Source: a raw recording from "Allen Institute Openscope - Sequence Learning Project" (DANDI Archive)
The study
Head-fixed mice on a wheel passively watch three 2 s greyscale natural movie clips (A, B, C) before, during and after training on the fixed order A-B-C. Four visual cortical areas are imaged at two depths each, to ask whether neurons come to predict a learned sequence.

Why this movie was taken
It is one of many recordings, not chosen for its content: a random-order session after 3 training sessions, 69 min in. Awake male mouse 683238, 108 days, Cux2-CreERT2;Camk2a-tTA;Ai93; GCaMP6f in upper-layer excitatory neurons brightens with firing. Single-plane two-photon imaging, posteromedial visual cortex (PM), 152 µm deep. Left: fluorescence, fixed contrast. Right: dF/F against each pixel's clip median, 0% black to +34% white; speckle is noise. 142 frames, 0 to 59.32 s, about 0.42 s apart, each averaging 4 raw frames; 1.17 µm per pixel; smoothed, motion-corrected by the authors, no bleaching correction. Onsets (s): A -1.2, C 0.8, grey 2.8, A 4.8, 6.8, grey 8.8, 10.8, A 12.9, B 14.9, 16.9, 18.9, C 20.9, 22.9, 24.9, B 26.9, C 28.9, 30.9, 32.9, grey 34.9, C 36.9, grey 38.9, A 40.9, C 42.9, B 44.9, C 46.9, B 48.9, 50.9, A 52.9, 54.9, grey 56.9, C 58.9. Wheel speed: mostly 4 to 9 cm/s (negative sign) at 18-51 s, otherwise mostly near 0.

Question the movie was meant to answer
Which cells, if any, change in fluorescence, when, and is there any relation to the clips, grey screen or running?

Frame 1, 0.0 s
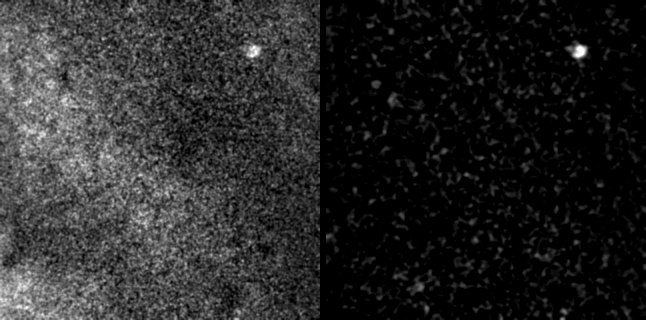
The tissue is upper layer 2/3 of PM, a higher visual area in an awake mouse. GCaMP6f is expressed in excitatory pyramidal neurons, which receive visual input from V1 and thalamus along with feedback and neuromodulatory signals tied to running and arousal. Spikes open voltage-gated calcium channels, and the calcium that enters brightens the indicator. In other work, GCaMP6f rises within tens to hundreds of milliseconds and fades over several hundred, so each 0.42 s frame pools recent firing. With the clips in random order after three training sessions, the recording can test whether cells follow a particular clip, grey screen or running, though one minute gives few repeats.

The population is now mostly quiet, as expected of sparsely firing layer 2/3 cells. One compact, soma-sized source is strongly active, saturating the dF/F scale at over 34% above its own median; it is probably a single pyramidal neuron. Clip A has been on for 1.2 s and the mouse is nearly still, so running is an unlikely driver, but its onset was not filmed and A cannot yet be credited. The diffuse baseline glow is probably neuropil and dim somata, its darker zones perhaps vessel shadow or weaker expression. Two faint, neighbouring soma-sized patches in the brighter tissue rise just above the noise, so they may be weakly active neurons, but one frame cannot settle it.

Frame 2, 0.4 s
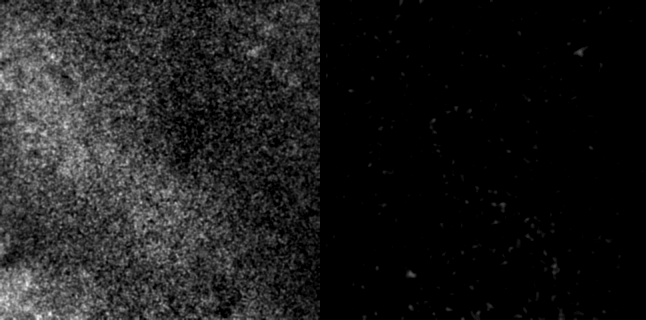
The active cell has lost most of its GCaMP6f signal within one 0.42 s frame, falling to about a third of its height above its surroundings, while clip A is still on. If its firing stopped or slowed sharply, calcium would be pumped out and buffered and the indicator would unbind it. GCaMP6f can fade about this fast after a short burst, so brief firing rather than a response lasting through A is the simpler reading, though A may still have triggered it.

The rest of the field dims too, but probably not because its cells changed. The drop is nearly the same in dark zones as in bright tissue, whereas falling neuropil activity or a loss of focus should cost bright tissue more. Stray light added over the whole image, probably from the stimulus screen, fits better. It cannot explain the cell's decay, which is clear against its own surroundings. No other soma clearly turns on, and with the mouse nearly still, running does not explain the change.

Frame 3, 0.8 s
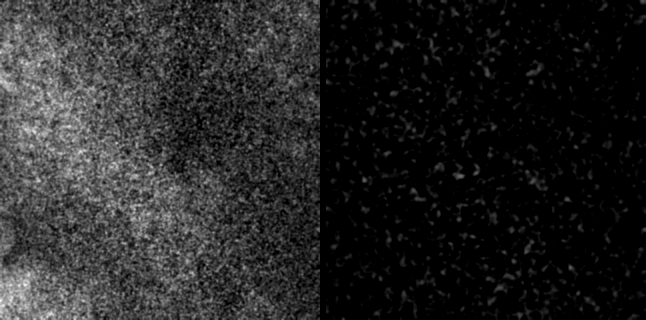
The previously active neuron has now faded into the noise, so its calcium appears to have returned close to resting level within about 0.8 s. That fits a short burst followed by clearance of calcium and unbinding from GCaMP6f. The decay began while clip A was still showing, so the switch to C did not cause it.

The surrounding tissue partly recovers as weak dF/F speckle returns across most of the field, without any soma-shaped source standing out. The rise is again almost the same in dark and bright tissue, so returning stray light remains a better reading than neuropil activity or a change of focal plane. Because the neuron has also lost its contrast against its neighbours, this background did not hide it.

Clip C is only just starting, leaving little time for a visual response and indicator rise, so this frame cannot test whether PM cells respond to C.

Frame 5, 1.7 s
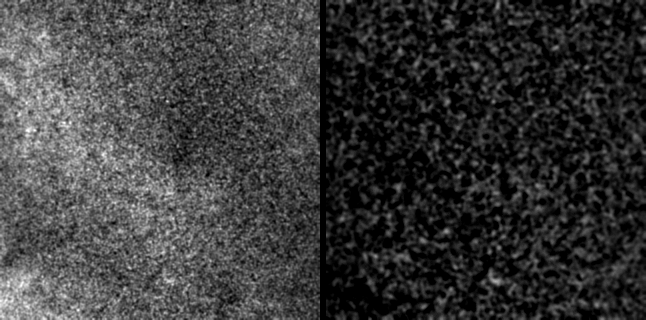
One probable pyramidal neuron fires briefly early in clip C. At 1.3 s, about half a second after C began, a compact, soma-sized source toward the lower part of the field saturates the dF/F scale, where nothing stood out at 0.8 s. By 1.7 s only a faint, less compact remnant is left. C is still playing, so this is probably a short burst followed by calcium clearance, not firing sustained through the clip. The timing suits a response to C's opening or to the A-to-C change, but a single event could equally be spontaneous. The mouse is nearly still, which makes running an unlikely cause.

The surrounding field brightens weakly almost everywhere and stays raised at 1.7 s. Dark and bright tissue gain about the same amount, so this is probably more stray light, with the clip's own brightness, and not a rise in neuropil activity. Because the field stays bright while the cell fades, general dimming cannot explain the cell's decline.

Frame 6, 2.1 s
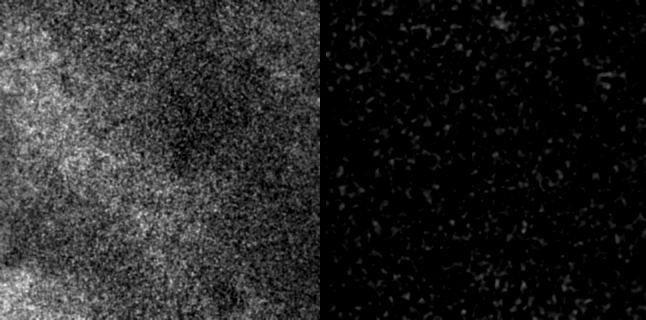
The neuron that fired early in clip C has now faded into the noise, about 0.8 s after its peak and with C still playing. This supports a short burst followed by calcium clearance. The cell no longer stands out from its immediate surroundings, so the general dimming of the field in the same interval is not what removed it.

That dimming is the larger change in the image: within one 0.42 s frame, dF/F falls from weakly raised almost everywhere to mostly at or below the median. It removes nearly the same amount from dark and bright tissue. A drop in neuropil activity or a small axial movement should act more strongly where the tissue glows, so a fall in stray screen light is again the likelier cause.

A faint, streaked patch near the field's edge and a weak, roughly soma-sized one near the top could be neurons starting to fire, but neither rises clearly above noise. No clear new response to C appears, and the mouse remains nearly still.

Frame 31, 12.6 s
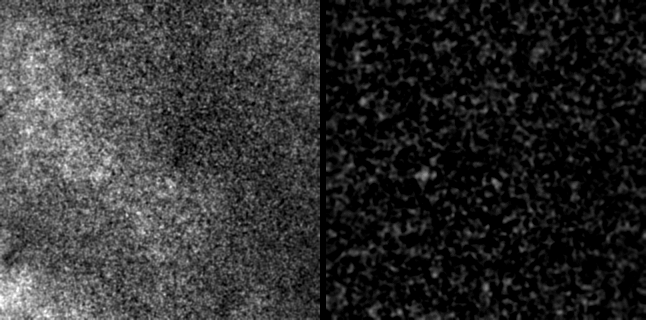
A group of probable pyramidal neurons fires through two showings of clip A, then falls mostly quiet in grey. By 5.5 s, 0.7 s into the first A, the cell seen at 0.0 s is bright again across the dark zone. A lower neuron, another in the brighter tissue and the neighbouring pair join it. When A repeats at 6.8 s, the first cell and the lower one again fire strongly while the others respond less, and both have largely faded by 9.3 s. The first cell has now been active in three As, so drive by A is likely. Some running accompanied the first A but not the second, so locomotion is not required.

One cell in the brighter tissue is active at 12.6 s in grey, though weaker. It first brightened at 5.9 s, late in A, and stayed detectable until 9.7 s, almost a second into grey. It returned at 11.8 s, 3 s after A ended and too late for an ordinary offset response. Spontaneous or internally driven firing is the likeliest reading, in a cell that is also active around A. Its long, modest signals suggest repeated spikes more than one burst.

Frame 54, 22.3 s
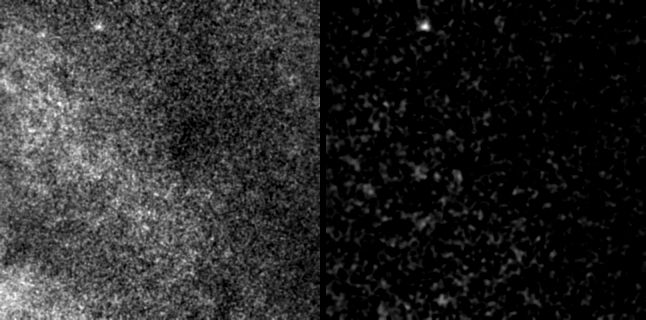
Separate neurons mark successive moments as A gives way to three Bs and then C. At 13.5 s, 0.6 s into A, at least six somata fire together, including the cell across the dark zone, the neighbouring pair and the lower neuron seen in the earlier As. A different neuron, beside the dark zone, then answers each B late: it saturates at 16.8, 18.5 and 20.6 s, 1.6 to 1.9 s after onset. Its repeated timing makes late-B drive likely, and it holds both near rest and after running begins.

A lower neuron is faint at 21.0 s, just after C starts, and saturates at 21.5 s. It lies at the same site as the burst at 1.3 s, so one cell has now fired early in two Cs, after A and after B. A third neuron, near the top, peaks at 21.9 s, 1.0 s into C, and is fading at 22.3 s; it was silent at that point in the first C.

In other work running often lowers activity in PM (PMC8967903), so locomotion is no simple explanation. The field-wide flicker recurs at fixed points in each clip and is nearly flat in grey, as stray screen light would be.

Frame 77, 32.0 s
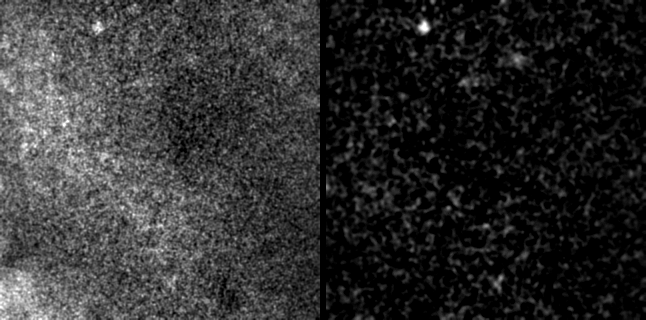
A probable pyramidal neuron near the top now fires at nearly the same point in every C. It peaks at 24.0, 26.1 (weakly), 29.9 and 32.0 s, 1.0 to 1.2 s after successive onsets, matching 21.9 s, and stays silent in the B at 26.9 s. It has almost faded by 30.7 s, so the newest event is a fresh burst. A feature arriving mid-clip is the likeliest driver. A neighbour joins less reliably, strongly at 26.1 s but not at 29.9 or 32.0 s, and a weaker neuron by the dark zone fires with it at 24.0, 26.1, 29.9 and 32.0 s.

The lower, early-C neuron is active at 23.6, 29.4 and 31.6 s, 0.5 to 0.7 s into C, but misses the C at 24.9 s. The late-B cell fires again at the end of B, peaking at 29.0 s.

Preference is not perfect. The cell across the dark zone and the lower neuron, both active in A, fire around the B-to-C switch at 29.0 to 29.4 s with no A on screen. Steady running cannot set these timings but could change gain. Learned prediction is not established.

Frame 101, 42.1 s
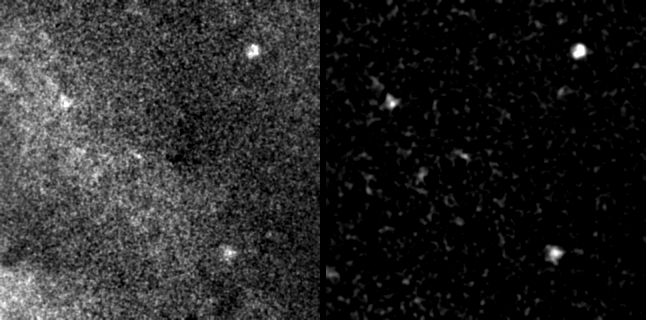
A group of probable pyramidal neurons fires together as clip A replaces grey screen, reassembling much of the set active in the earlier As. The field is quiet at 40.0 s, in grey. By 41.2 s, 0.3 s after A began, two neighbouring cells in the brighter tissue and one across the dark zone are active, with a lower cell just starting. The lower cell and the second neighbour strengthen by 41.7 s. The pair then fades unequally, while the cell across the dark zone stays saturated at 42.1 s. Another member from 5.5 and 13.5 s is only weak now, so participation varies. Visual drive by A's early content explains the recurrence better than steady running or the contrast step from grey, because the same cells also fire when A follows A.

Before this, the two Cs at 32.9 and 36.9 s again engaged the early-C cell (33.2 and 37.4 s), then the top cell and its neighbour (33.7 to 38.3 s), all of which stay silent in A. Grey is not wholly silent: sources at the field's edges brighten at 35.3 to 35.8 s, and another cell fires at 40.4 to 40.8 s, just before A, probably spontaneously.

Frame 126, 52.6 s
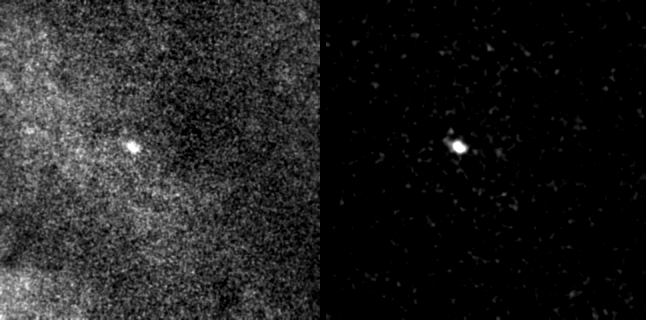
A single probable pyramidal neuron beside the dark zone fires late in every B of this interval. It saturates dF/F at 46.7 to 47.1 s, at 50.5 s and at 52.6 s, peaking 1.6 to 1.8 s after each onset, and returns to noise between the last two, so each is a fresh burst. It sits at the same site as the cell that fired late in the four earlier Bs, making seven of seven, and it has stayed silent through clip A and grey.

Drive by a feature late in B is the likeliest reading. Learned prediction is not needed, because the cell fires whether B is followed by C, B or A. The last burst comes when running has largely stopped, so locomotion is unnecessary.

The two Cs at 42.9 and 46.9 s weakly engage the early-C cell and then clearly drive the top cell, about 44.2 and 48.0 s, so C's order recurs. Two cells seen in A fire outside it: the lower one near the end of B at 46.7 to 47.1 s, another late in C at 48.4 s. Clip content is therefore carried by largely, but not strictly, separate subsets.

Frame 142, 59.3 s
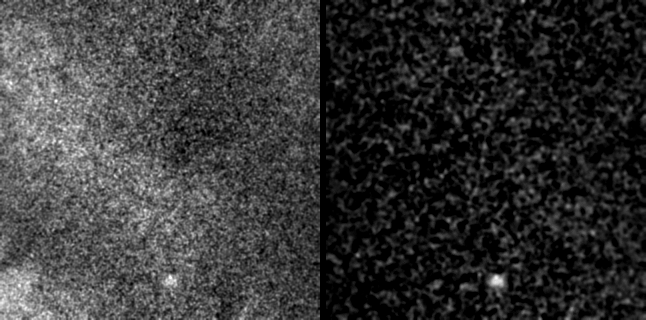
A single probable pyramidal neuron low in the field switches on as clip C replaces grey screen, most simply a visual response to C's opening. At 59.3 s, about 0.4 s after C began, it is clearly active, where no soma stood out clearly from 57.2 to 58.9 s. It occupies the site active 0.3 to 0.7 s into earlier Cs, and has now fired in ten of eleven, though weakly in some. Those Cs followed A, B, C and grey, so C's early content drives it whatever precedes it, and neither a learned sequence nor a step from grey is required. The lower cell seen in A is a different neuron, about 75 µm away.

Before grey, A played twice with the mouse still. The cell across the dark zone fired strongly both times, peaking at 53.9 and 56.0 s, and one of the neighbouring pair joined it. The other neighbour and the lower A cell were faint or silent. The A response has thus narrowed to fewer cells, perhaps through adaptation or a change of state; the persisting bright responses argue against bleaching. The recording ends before the top cell's usual time in C.

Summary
Layer 2/3 excitatory neurons in PM fired sparsely, in bursts that GCaMP6f mostly reported as rises lasting one to five frames. Different cells marked different clips and moments. The cell across the dark zone fired in all seven As: at 0.0 s, then from about 5.5, 7.2, 13.5, 41.2, 53.4 and 55.5 s, 0.3 to 0.7 s after each filmed onset. A varying group joined it, most fully near 5.5, 13.5 and 41.7 s. A cell beside the dark zone fired late in all seven Bs (peaks 1.6 to 2.1 s after onset). A lower cell fired early in ten of eleven Cs, and a top cell 1.0 to 1.3 s into nine of the ten Cs filmed long enough to test it. One cell was active both around A and in grey (11.8 to 12.6 s). Bursts probably reflect sparse visual drive followed by calcium clearance. The field-wide flicker is not a population response: it adds nearly equally to dark and bright tissue, repeats at fixed points in each clip and is nearly flat in grey. It is most likely stray screen light, and a similar pattern appears in two other recordings from this mouse.

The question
Yes, for several cells. The A, late-B, early-C and top C cells each repeat at a consistent point in one clip, far more than in the others, and none responds consistently to grey. Selectivity is not absolute: the A cell and a lower A cell also fired at the B-to-C switch near 29 s, and the lower one again late in B at 46.7 s. The A and late-B cells respond both near rest and during running, so locomotion is unnecessary for them. Responses recur whatever clip precedes or follows, so learned prediction is neither needed nor ruled out. Firing at 11.8 to 12.6 s and 40.8 s, in grey, looks spontaneous. Running effects on gain remain largely untested.

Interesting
1. Clip A recruits a recurring ensemble that shrinks. The A cell and one of the neighbouring pair rise in all seven As, but the other neighbour, the lower cell and a further member are faint or silent by 52.9 and 54.9 s. The A cell still answers immediate repeats. Adaptation, state or slow drift could explain the loss. Confidence is moderate for the narrowing and low for cause. Test with many As, pupil size and controlled repeats, then holographic stimulation of one member.

2. The top C cell and its neighbour are silent in the first C, with the mouse nearly still; all of their C responses come during the running period. Running might raise their gain, although in other work running often lowers activity in PM (PMC8967903). One resting trial gives low confidence. Test with many Cs sorted by speed.

3. Cells tile clip time: early and mid C, late B. In V1, movie responses also come as episodes precise in time but variable in gain (PMC8397750). They could encode visual features or elapsed time. Confidence is high for reproducible timing and low for mechanism. Test by shuffling, slowing or reversing clip frames: feature cells should follow the image, timing cells the delay.

